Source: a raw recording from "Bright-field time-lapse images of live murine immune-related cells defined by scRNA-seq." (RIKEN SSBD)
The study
Single live mouse cells were filmed in bright field, then isolated by an automated cell picker and profiled by single-cell RNA sequencing, which gave each cell its type. One set covers three cell lines (T cell, leukemia, hematopoietic progenitor); the other covers primary peripheral blood mononuclear cells (CD4+ T, CD8+ T and B cells).

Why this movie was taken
It is one of many recordings in the primary blood set, made to pair live images with a sequencing-defined type. This cell was typed as CD8+ T; any other cell in view is of unknown type. Single greyscale panel, one focal plane, Nikon Ti2-E inverted microscope, 20x objective. There is no fluorescent marker: brightness is optical contrast and depends on focus. 30 frames, 1 min apart, 0 to 29 min. The field is 32 x 32 µm, enlarged 4x to 0.08 µm per pixel (original 0.32 µm), with fixed contrast and no frames dropped or averaged. The crop appears to be re-centred on the cell (inferred), so travel cannot be read and neighbours or debris may shift. No treatment, stimulus or control is recorded; medium, temperature and substrate are unknown.

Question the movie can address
What do the outline, internal texture and immediate surroundings of this cell look like over 29 min, and do they change?

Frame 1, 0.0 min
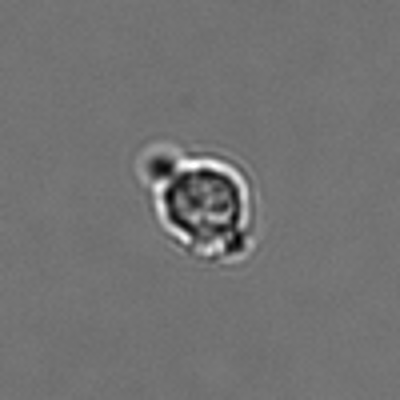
This is a single mouse blood lymphocyte, later typed by its transcriptome as a CD8+ T cell, the lineage that recognises peptide on MHC class I and can mature into a killer. In resting lymphocytes generally, a large nucleus of patchy chromatin nearly fills the cell, leaving a thin rim of cytoplasm under an actin cortex. Cortical tension keeps such a cell round; local actin assembly or cortical weakening lets it ruffle, bleb or polarise into a crawling shape. With no stimulus recorded, the movie probes this baseline: whether shape, interior and surroundings hold for half an hour.

The cell is now compact and mostly rounded, about 6–7 µm across, as expected for a small, unactivated lymphocyte, with a continuous smooth edge around most of it. The mottled interior probably reflects mainly nuclear chromatin, though no nuclear boundary can be resolved. At one end the smooth edge gives way to an irregular, granular margin beside a small dense body, possibly a ruffle, a bleb or a short uropod-like tail. Nearly opposite, a rounded body about 2 µm wide touches the surface; its blurred halo suggests it lies at another focal height. It could be a bleb, or an adhering platelet or fragment. One frame shows neither polarity nor viability.

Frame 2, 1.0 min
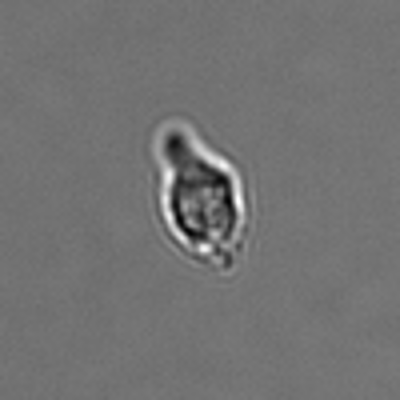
The T cell has left its rounded shape and stretched along one axis within a minute, while travelling about 13 µm over the faint background texture. Its body narrows from about 6 to 5 µm, and the rounded body at its surface now joins it through a broad, tapering neck under one continuous edge. That makes a protrusion of the cell itself more likely than the adhering platelet or fragment I suggested earlier, though a particle carried on a new protrusion remains possible.

The travel runs within about 10° of the line from the rounded body to the granular end, so the granular end leads and the rounded body trails. This fits amoeboid T-cell polarisation, with the granular margin as a small ruffled front built by actin and the rounded body as an early uropod. The mottled, probably nuclear, region ends at a dark band before the neck, with smoother material behind it, so some cytoplasm probably trails the nucleus. Myosin contraction could be shaping this rear, or it could be dragged by adhesion; bright field cannot separate these. Passive drift could add to the travel, so one step does not prove crawling.

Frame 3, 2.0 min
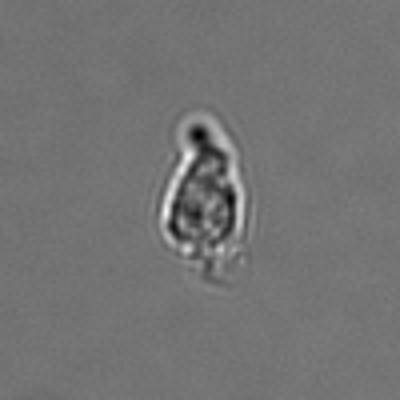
The T cell keeps advancing with its granular end in front and is remodelling that front into thin extensions. There, low-contrast processes reach about 3 µm beyond the body, and a faint curved edge suggests a flat sheet. This fits a lamellipodium or ruffle built by branched actin assembly; retraction fibres would also look thin, but would be expected at the trailing end. The cell moves about 12 µm in the minute, almost exactly along its knob-to-front axis, which supports this polarity, although some passive drift is possible.

At the rear, the broad protrusion has tapered, leaving a compact, dense knob on a narrower neck. Its broad halo suggests it sits at another height, as a raised uropod might. In crawling T cells generally, myosin-rich cortex squeezes the rear; in mouse CD8+ T cells polarised by chemokine, endo-lysosomes gather in the uropod (PMC13503823). The patchy material between neck and mottled region could be such organelles, and the indentation in one flank could mark local contraction. An attached particle remains possible.

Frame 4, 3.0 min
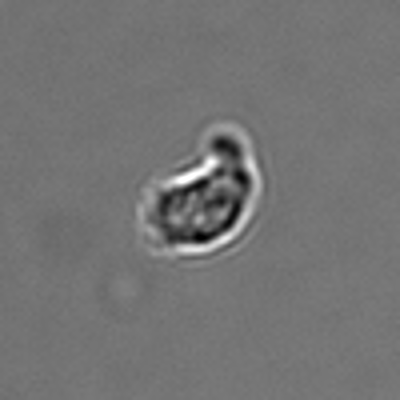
The T cell appears to be turning: its body axis has swung by roughly 60° in a minute, while the knob remains at the opposite end. The body now bends relative to the knob, with one flank straight to slightly concave and the other bulging. That argues against simple rigid rotation by drift and favours active steering.

The thin processes, about 3 µm long, have given way to a continuous, low-contrast fringe, some 1–2 µm deep across most of the end away from the knob. This supports a lamellipodium-like front and makes retraction fibres less likely. Branched actin has probably grown on one side of the front while older extensions retracted, pulling the cell body around.

The knob has broadened but stays joined by a neck, strengthening the uropod reading, though a carried particle is not excluded. The mottled interior has realigned with the body, as a deformable nucleus would. The cell covers about 14 µm in this minute, but its path bends by only about 15° toward the new front, so the body has swung much further than the course has changed.

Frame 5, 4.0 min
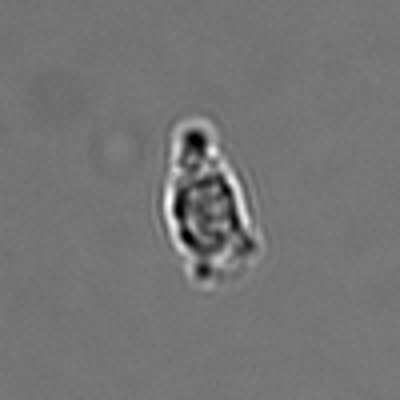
The T cell has swung back by about 60°, close to the axis it held two minutes ago, and straightened into a classic hand-mirror shape about 12 µm long: front, mottled nuclear region and knob now lie nearly in line. The sideways front therefore did not hold, and the path barely changed. The knob merges through a widened neck holding granular material, separated from the nuclear region by a dark band. That strengthens the uropod reading, with organelles probably packed behind the nucleus and myosin contraction tapering the rear.

At the front, the even fringe has become a faint curved sheet between two dense points about 4 µm apart. These could be ruffles or folds where branched actin is growing unevenly, or small adhering particles.

Two faint out-of-focus marks and the background texture all shift about 11 µm rearward relative to the cell. The cell therefore advanced nearly 12 µm toward its fringed end, close to the average of more than 10 µm/min reported for T cells in lymph nodes (PMC4865483). This supports the front–rear assignment, although a contribution from drift is not excluded.

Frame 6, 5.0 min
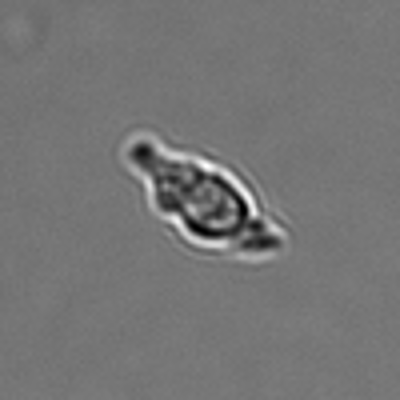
The T cell is turning again and still moving with its front and rear intact. Its axis swings about 40°, toward the side of one of the two dense points at the earlier front. The broad sheet has collapsed into a narrow, dense projection about 3 µm beyond the nuclear region. Probably branched actin persisted on the turning side while the rest retracted or folded; a tilted ruffle would also look dense.

One faint mark, the same as before, shifts about 12 µm rearward relative to the cell. This time the path itself bends by nearly 40° with the cell axis, unlike the swing two minutes ago. Travel that turns with the cell is expected of crawling and not of drift alone, although drift could still add to its speed.

The trailing part has lengthened: granular material fills a wider compartment between knob and nuclear region, bulging on one flank behind a clear indentation. Myosin contraction may be squeezing the cell there as the nucleus moves forward. The knob stays attached on a narrow neck, as a uropod should.

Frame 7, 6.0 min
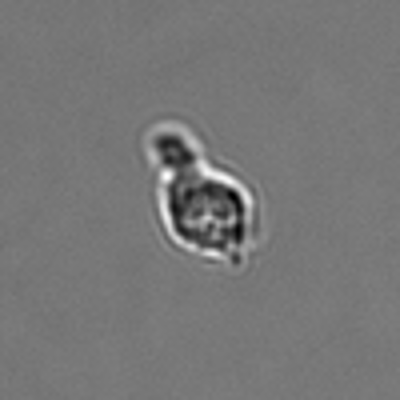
The T cell has pulled in its front and partly rounded up, the first clear loss of the extended crawling shape since it polarised. End to end it shortens from about 14–15 to 12 µm, and its body becomes a compact, nearly round 6–7 µm. The dense leading projection has shrunk to a dot about 1 µm wide at one corner, so branched actin has probably disassembled there faster than it was rebuilt.

The granular compartment behind the nuclear region is no longer distinct. Meanwhile the knob has grown to about 3 µm long, with a paler centre, behind a neck indented on one flank. Myosin contraction may have moved some contents into the knob and drawn the rest into the body, though a height change could also alter the knob's look.

Polarity is weakened rather than lost: the uropod-like rear persists as the axis swings about 25°. The cell still covers about 12 µm during this minute, so the contraction is not a halt. The rear has probably caught up with the front while the cell kept moving, or drift carried it on.

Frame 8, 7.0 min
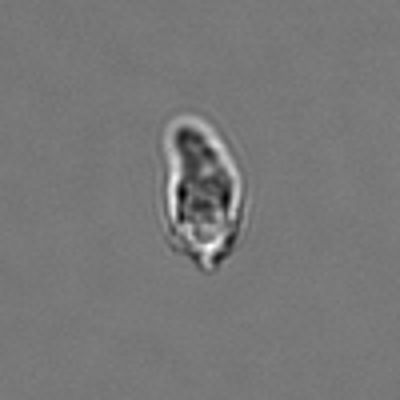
The T cell has ended its brief rounding and stretched again along nearly the same axis, rebuilding its front at the end where the small dot remained. Its body narrows from about 6–7 to 5 µm while overall length stays near 12 µm. Dark, irregular folds now flank the front and converge on a blunt tip, with a faint fringe on one side. Branched actin has probably regrown there as a ruffled lamellipodium, so the residual polarity survived the withdrawal.

The rear changed too: the neck is no longer distinct, and the knob merges with the body as a broad, tapering tail under one smooth edge, with patchy material running through it. This makes a carried particle unlikely and favours a uropod continuous with the cell. Cytoplasm and organelles probably spread back into the neck as the body narrowed.

The axis swings only about 20°, and the path bends with it by about 25°. The cell covers about 10 µm in the minute, only slightly less than before, so front withdrawal and regrowth take place without stopping its travel.

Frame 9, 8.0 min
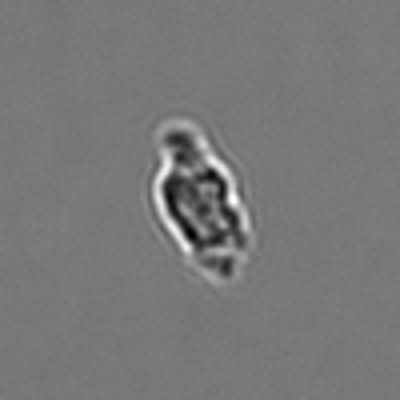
The T cell shows a defined rear knob again while keeping the same polarity: the broad tail of a minute ago is once more a knob, about 3 µm wide, set off by a neck that is most indented on one flank. The neck is only a few tenths of a micrometre narrower than a minute ago, close to what these images can resolve. Pulsed myosin contraction could make it come and go, but a small change in height or viewing angle could look the same. Patchy material remains in the knob, while the body stays about 5 µm wide, so any redistribution of contents was local.

The front has changed form more clearly. The splayed folds and blunt tip have given way to a compact wedge about 2 µm long, separated from the mottled, probably nuclear, region by a pale band. The ruffles probably folded or merged into a thicker pseudopod, though the darker body rim suggests a height shift may contribute.

The axis swings only about 10°, length stays near 12–13 µm, and the cell moves nearly 12 µm along that axis. This is remodelling of both ends during steady forward travel.

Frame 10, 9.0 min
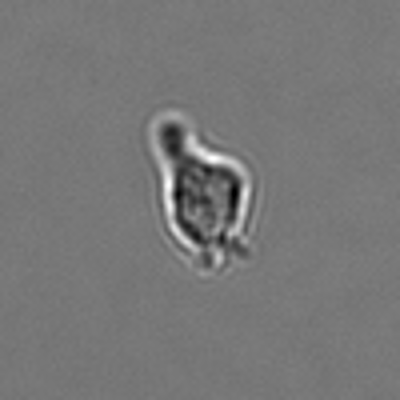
The T cell draws its rear into a slimmer, longer tail while its front splits in two. The uropod-like knob keeps an outline about 3 µm across, but its core becomes denser and loses its patchy texture, and the neck thins slightly as the body widens from about 5 to 6 µm. Myosin contraction may have pushed cytoplasm, and perhaps organelles, forward out of the rear, though a change in height would also make the knob look denser and more uniform. The rear is lopsided: one flank runs almost straight into the tail, while the other bends inward below a broad shoulder, leaving the uropod off-centre.

At the front, the wedge has given way to a short, blunt stub and a thin process about 2 µm long, separated by a pale gap. Branched actin has probably persisted at two sites and collapsed between them. In crawling T cells, such competing protrusions often precede a turn, but the overall front–rear axis has barely moved. The cell advances about 13 µm along this axis, so splitting of the front has not slowed it.

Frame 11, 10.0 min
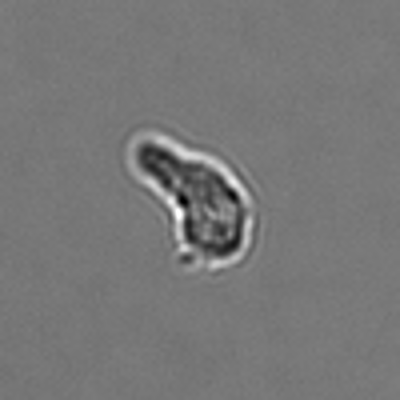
The T cell has withdrawn most of its front and curved into a comma, while its rear has refilled. Of the two competing protrusions, the thin process is gone, leaving a smooth, rounded edge, and the stub persists only as a dense dot about 1 µm across at the opposite corner. Branched actin has probably collapsed at one site and dwindled at the other, much as it did at 6 min, though a small adhering particle could look like this dot.

The tail's neck has widened by about 0.6 µm, with a paler, textured interior that runs into the body. Contraction there has probably relaxed, letting cytoplasm flow back, although a height change could exaggerate it.

The tail now bends toward the flank carrying the dot, leaving that side concave and the other convex. The path bends the other way, about 20° toward the convex flank, and the cell still covers 13 µm in the minute. The surviving dot is therefore not leading the cell; it may be a remnant left at the side as the cell turns.

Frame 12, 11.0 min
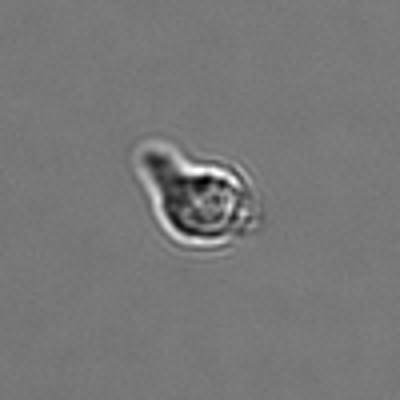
The T cell is building a new front on the side toward which its path had begun to bend. The dot-like stub at the concave corner is gone, and a granular, ruffled fringe 1–2 µm deep now projects from what was the convex flank. The active site has moved roughly 100° around the body, while the overall axis has swung only about 20–25° because the tail has stayed in place. Branched actin has probably started afresh there as the old site collapsed. The bend of the body has also reversed.

The cell travels about 11 µm in the minute on nearly the same course as the minute before. The new front therefore forms ahead of an established direction, so here polarity may be following the travel as much as setting it.

The body has shortened and rounded to about 5–6 µm, and the tail has become smaller, darker and more uniform. Contraction has probably pushed its contents forward again, although a raised tail would also blur its texture. A pale arc now partly encloses the mottled region just behind the fringe, possibly the nuclear edge, with dark patches that could be condensed chromatin.

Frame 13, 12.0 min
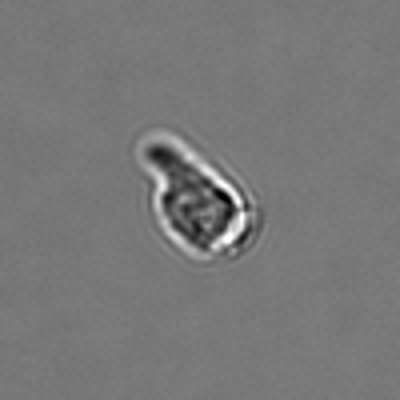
The T cell has turned its new front into a compact cap and lined it up with the tail, so the front that started on the flank is now the working leading end. The granular fringe is replaced by a smoother crescent about 4 µm wide and 1–1.5 µm deep, roughly opposite the knob, and the cell lengthens from about 11 to 12 µm. Branched actin has probably merged the small ruffles into one thicker pseudopod. A bleb could also look smooth, and a change in height could sharpen its bright inner band.

The indentation has switched sides: the previously concave flank is now nearly straight, while the opposite one pinches in at the neck. Cortical contraction has probably shifted across the rear as the body realigned, though the axis swings only about 10°. Patchy material extends into the neck, but the knob stays dense. The pale arc I suggested might be the nuclear edge is gone, so that reading is weakened.

The cell covers about 10 µm in this minute, less than in the preceding four. Its travel has slowed slightly while the front was being rebuilt.

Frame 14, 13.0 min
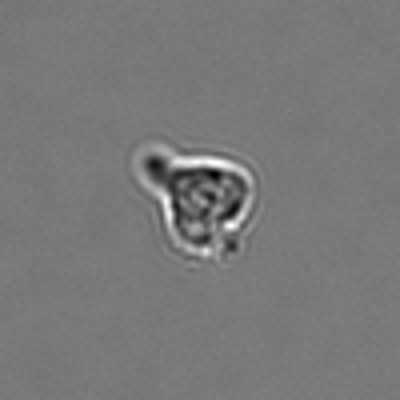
The T cell has lost its new front within a minute and drawn itself up, its third withdrawal after those near 6 and 10 min. It shortens from about 12 to 10 µm, while the body widens across the axis from about 6 to 7 µm. The front cap has shrunk to a dot about 1 µm wide, so branched actin has probably collapsed there faster than it was rebuilt, although a retracting bleb is also possible.

The dot sits outside a pale gap in the margin, between two rounded lobes. The cortex may be folding inward where the front retracted, or the lobes may be bulging as contraction redistributes cytoplasm; a remnant ruffle overlying the edge could also blur the gap.

The long neck has shortened and its patchy material has probably merged into the body, leaving a dense knob about 2 µm wide. With the knob still opposite the dot and the axis nearly unchanged, rear polarity survives. Neither lobe is yet a new front. The cell still moves nearly 10 µm in the minute, the slowest step so far, as expected if a working front adds to its speed.

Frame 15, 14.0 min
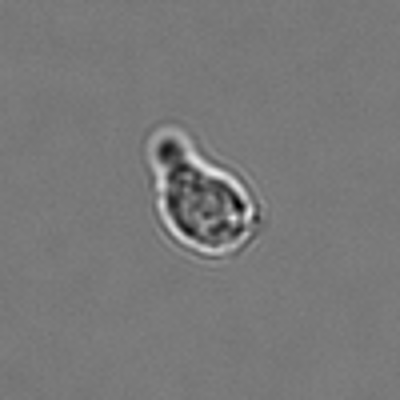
The T cell has smoothed over the split at its former front and drawn into a pear shape without building a new leading edge. The two lobes have merged into one rounded end, and the body narrows across the axis from about 7 to 5.5–6 µm. Cortical tension has probably pulled the margin taut after the protrusion retracted. The rapid closure fits a transient fold or overlying ruffle, and neither lobe became a front.

The dot has shrunk to well under 1 µm and now lies on the other side of the cell axis, beside a small gap in the margin. It could be the last remnant of the ruffle carried round the surface, a new small protrusion, or a particle.

The body has extended back toward the knob, with patchy material again reaching the base of the neck, so the shoulders have probably drawn in and moved contents rearward. The axis swings about 20°, but the dense knob persists, so the cell remains polarised at the rear while its front is nearly quiet. Travel slows further, to about 9 µm in the minute. It does not stop, so either a front too thin to see is still working or drift carries the cell.

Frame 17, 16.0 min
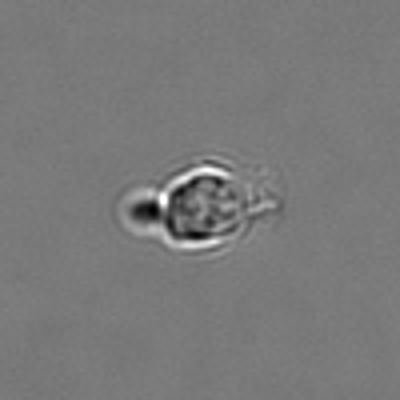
The T cell has ended its quiet spell by stretching first and then rebuilding a thin, flat front opposite the knob. At 15 min its body lengthens to about 8 µm without a distinct leading process, with an indentation midway along one flank. Cortical contraction there probably squeezed cytoplasm and the deformable nucleus forward.

By 16 min the body has shortened to 6–7 µm, and a faint ruffled sheet with a brighter fold reaches 2–3 µm ahead. The strong bright rim is lost only at this end, as if the margin had flattened. This favours a lamellipodium built by branched actin over a smooth, pressure-driven bleb.

The axis swings about 55° over the two minutes, toward the side where the dot lay. The path turns to the same side by nearly 30°, and the speed recovers to 11–12 µm/min. The turn in path begins with the stretch at 15 min, before the sheet is visible. The dot could have marked residual actin activity, but it cannot be followed into the sheet.

The dense knob is now sharply set off at the neck, consistent with renewed myosin contraction as the granular rear material joined the body. Rear polarity thus outlasted the loss of the front.

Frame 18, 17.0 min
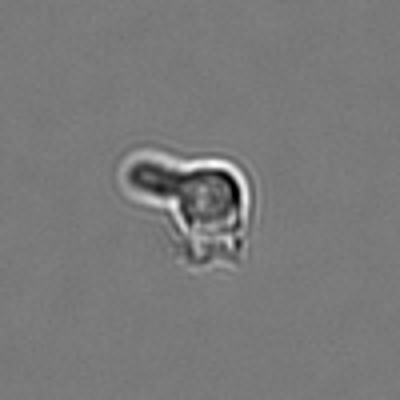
The T cell is making its sharpest turn so far, steering from the front while its rear lags. A broad ruffled front, 4–5 µm wide and about 3 µm deep, now points roughly 90° from the previous sheet, whereas the tail swings only about 20°, leaving the cell L-shaped. The flank near the former front has a smooth, strong rim again. Branched actin has probably collapsed there and expanded on the turning side, although the existing sheet could have pivoted between frames. Folds and a scalloped edge favour a lamellipodium over a single bleb.

At the rear, the dense knob has become a finger about 4 µm long with a paler interior and an open neck. Local contraction has probably relaxed, letting cytoplasm flow back from the body, now about 5 µm wide; a height change could exaggerate this. The mottled, probably nuclear, region stays at the bend, behind a dark arc and paler frontal cytoplasm.

Over this minute the cell travelled about 11 µm on its previous course, without bending toward the new front. The front has turned before the path and the rear.

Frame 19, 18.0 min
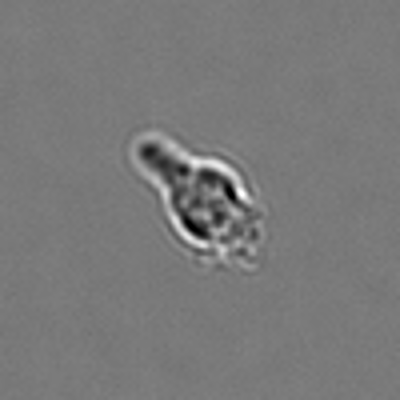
The T cell has straightened out of its sharp turn, with front and rear now in line and the whole cell stretched to about 14 µm. Both ends contributed: the tail swung another 25° or so toward the new heading, while the front came back about 45° from its most turned position. The cell therefore settled on an intermediate direction, and its path bends by about 25° to match. It covers about 14 µm, one of its fastest minutes. Branched actin has probably shifted across the leading edge as the contractile rear was drawn in behind it. The front had turned a minute before path and tail followed, as expected if the front steers.

The front remains a low-contrast sheet about 3 µm deep, but its scalloped folds have broken into smaller ruffles and dense spots, suggesting uneven local assembly and collapse. The tail now tapers from a broad base, with a dense tip and a compact spot at the neck, possibly a vesicle or organelle. The body interior looks coarser, and the arc behind the front is gone. Cytoplasm and the nucleus may have rearranged as the bend opened, but focus could also alter this texture.

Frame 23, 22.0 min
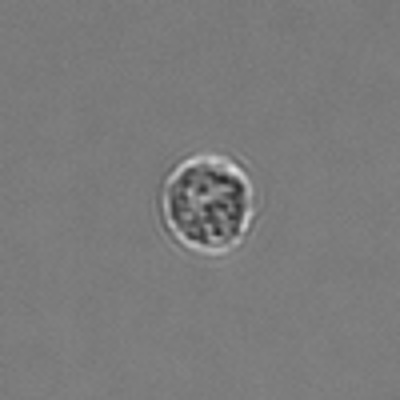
The T cell has lost both ends of its crawling shape and become a sphere, the first time the uropod has disappeared along with the front. At 19 min the broad ruffled sheet narrows to a stalk about 2 µm wide while the tail shortens and broadens, so retraction was under way at both ends. By 20 min the tail has merged into the body and only a dense corner remains near the former front. That corner is gone by 21 min, and the cell stays round, 6–7 µm across, at 22 min.

Branched actin has probably collapsed, while rear myosin activity lost its focus and cortical tension spread evenly. Earlier withdrawals kept a polarised rear; this is a deeper reset. The smooth, unblebbed edge gives no sign of apoptosis, though viability is untested.

The cell slows to 7–8 µm/min as it retracts, then covers 10–11 µm/min as a sphere, on much the same course. A sphere with no visible front is unlikely to crawl that fast. Round cells elsewhere in this set, including a B cell, move in similar directions at similar rates, so passive drift or rolling of a weakly attached cell is likely. Reduced adhesion therefore fits this rounding. The track has no jump and no second cell is in view at 19 or 20 min, which makes a switch to another cell unlikely.

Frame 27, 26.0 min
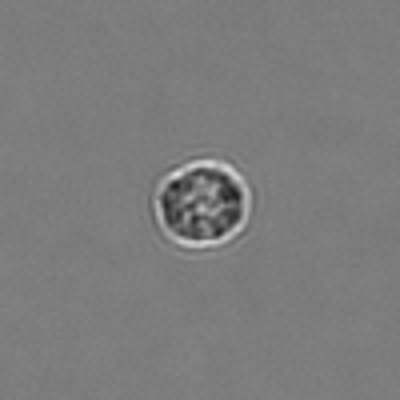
The T cell stays rounded and does not repolarise: from 22 to 26 min it builds no lasting front or uropod, and its diameter remains about 7 µm. Earlier withdrawals gave way to a new extension within a few minutes and kept a rear knob. This longer quiet state therefore supports a deeper loss of polarity. Cortical tension probably remains nearly even around the cell, with no site of actin assembly or contraction strong enough to break that symmetry. Small irregularities in the margin at 24 and 25 min lie at different sites and do not persist, so neither is a new front.

The sphere nevertheless keeps travelling, at 5–9 µm/min and on a nearly constant course. Without any visible front this is more likely drift than crawling. The interior mottling is hardly recognisable from one minute to the next, and the slightly longer axis shifts too. Rolling would explain both at once: a 7 µm sphere that rolled this far without slipping would turn well over a quarter turn each minute. Movement of the nucleus and organelles or small focus changes remain possible. Stable size without obvious blebbing or shrinkage gives no sign of lysis or apoptosis, but does not prove viability.

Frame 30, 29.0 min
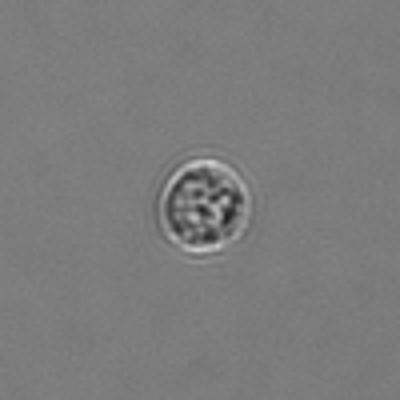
The T cell ends the movie still in its unpolarised, rounded state, which has now lasted about 8 minutes, longer than any earlier withdrawal. It stays about 7 µm across and builds no front or uropod. Its slight elongation at 26 min has turned by roughly a right angle by 29 min, and brief weak stretches of the margin at 27 and 28 min lie on different sides. The cortex is therefore probably under nearly even tension, with only small fluctuations that fail to grow into polarity.

The sphere still moves 8–11 µm each minute on a steady course, and its mottling and long axis change every minute. Rolling or tumbling of a loosely held, drifting cell explains this most simply; movement of its contents or focus changes could add to it, and the thinner rim at 29 min fits a small height shift.

Over 29 minutes, repeated front remodelling with a persistent rear gave way to symmetry, while travel continued. Loss of adhesion, fading signals or stress could be responsible, but the movie cannot show which, or whether the cell could polarise again.

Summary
A CD8+ T cell crawls by dividing its cortex into two zones: in such cells generally, branched actin pushes out a thin front while myosin contraction gathers the rear into a uropod. This cell began compact, with a knob at one pole (0 min), and stretched within a minute, the knob trailing. By 4–5 min it had a hand-mirror shape, with front, mottled, probably nuclear, region and knob in series. Faint background texture shows that it kept moving: about 12 µm/min while polarised (0–19 min), on a course that followed its front–rear axis. From 6 to 18 min its front repeatedly collapsed and reformed at new sites (withdrawn near 6, 10 and 13 min; a ruffled sheet at 16 min; a sharp turn at 17 min) without stopping this travel, while the rear persisted. Between 19 and 21 min both ends retracted, and the cell stayed a sphere about 7 µm across to 29 min. It still moved about 9 µm/min on a steady course, probably by passive drift or rolling, since round cells elsewhere in the set move similarly. Part of the earlier travel was therefore probably drift too. The cause of rounding is unknown, and no molecule was labelled.

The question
The movie answers the question clearly for outline and only partly for interior and surroundings. The outline changes from compact with a knob (0 min), to elongated with two distinct ends (5 min), curved (10 min), knobbed with a thin front sheet (16 min), and finally round (21–29 min). The interior is mottled throughout; its pattern shifts with shape and is hardly recognisable from minute to minute after rounding. Rolling is the simplest explanation, though movement of contents and focus cannot be excluded. The surroundings stay almost empty: faint out-of-focus marks appear around 3–5 min, and no neighbouring cell is seen touching this one. Re-centring does not fully hide travel, because the background can be followed. The unbroken track and the absence of a second cell make it very likely that one cell is seen throughout.

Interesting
1. The rear outlasted the front. The knob survived several front withdrawals up to 18 min, and at 17–18 min the front turned a minute before the path and tail followed. A stable contractile rear may store polarity while the front searches for direction. I am fairly confident of the pattern, less of the mechanism. Image F-actin and myosin light chain reporters together, then inhibit ROCK or Arp2/3.

2. Crawling and drift are mixed. The polarised cell's course turned with its axis and slowed when its front withdrew (12–14 min), yet the sphere still travelled at about three-quarters of the polarised speed. I am confident of the travel, moderately of the split. Film uncropped with free beads as flow markers and fixed beads as a reference. The uropod neck also widened and narrowed by up to about 0.8 µm (9–10 and 16–18 min); this could be contraction and relaxation, but needs fast three-dimensional imaging with a myosin reporter.

3. Polarity was lost at both ends within about two minutes and did not return for eight. Continued drift-like motion favours weakened adhesion, but fading chemokine or integrin signals, or stress, are possible. I am confident of the rounding, but not of its cause. Use a viability dye and adhesion imaging (interference reflection), compare ICAM-1 with non-adhesive substrates, and add chemokine to test whether polarity returns.

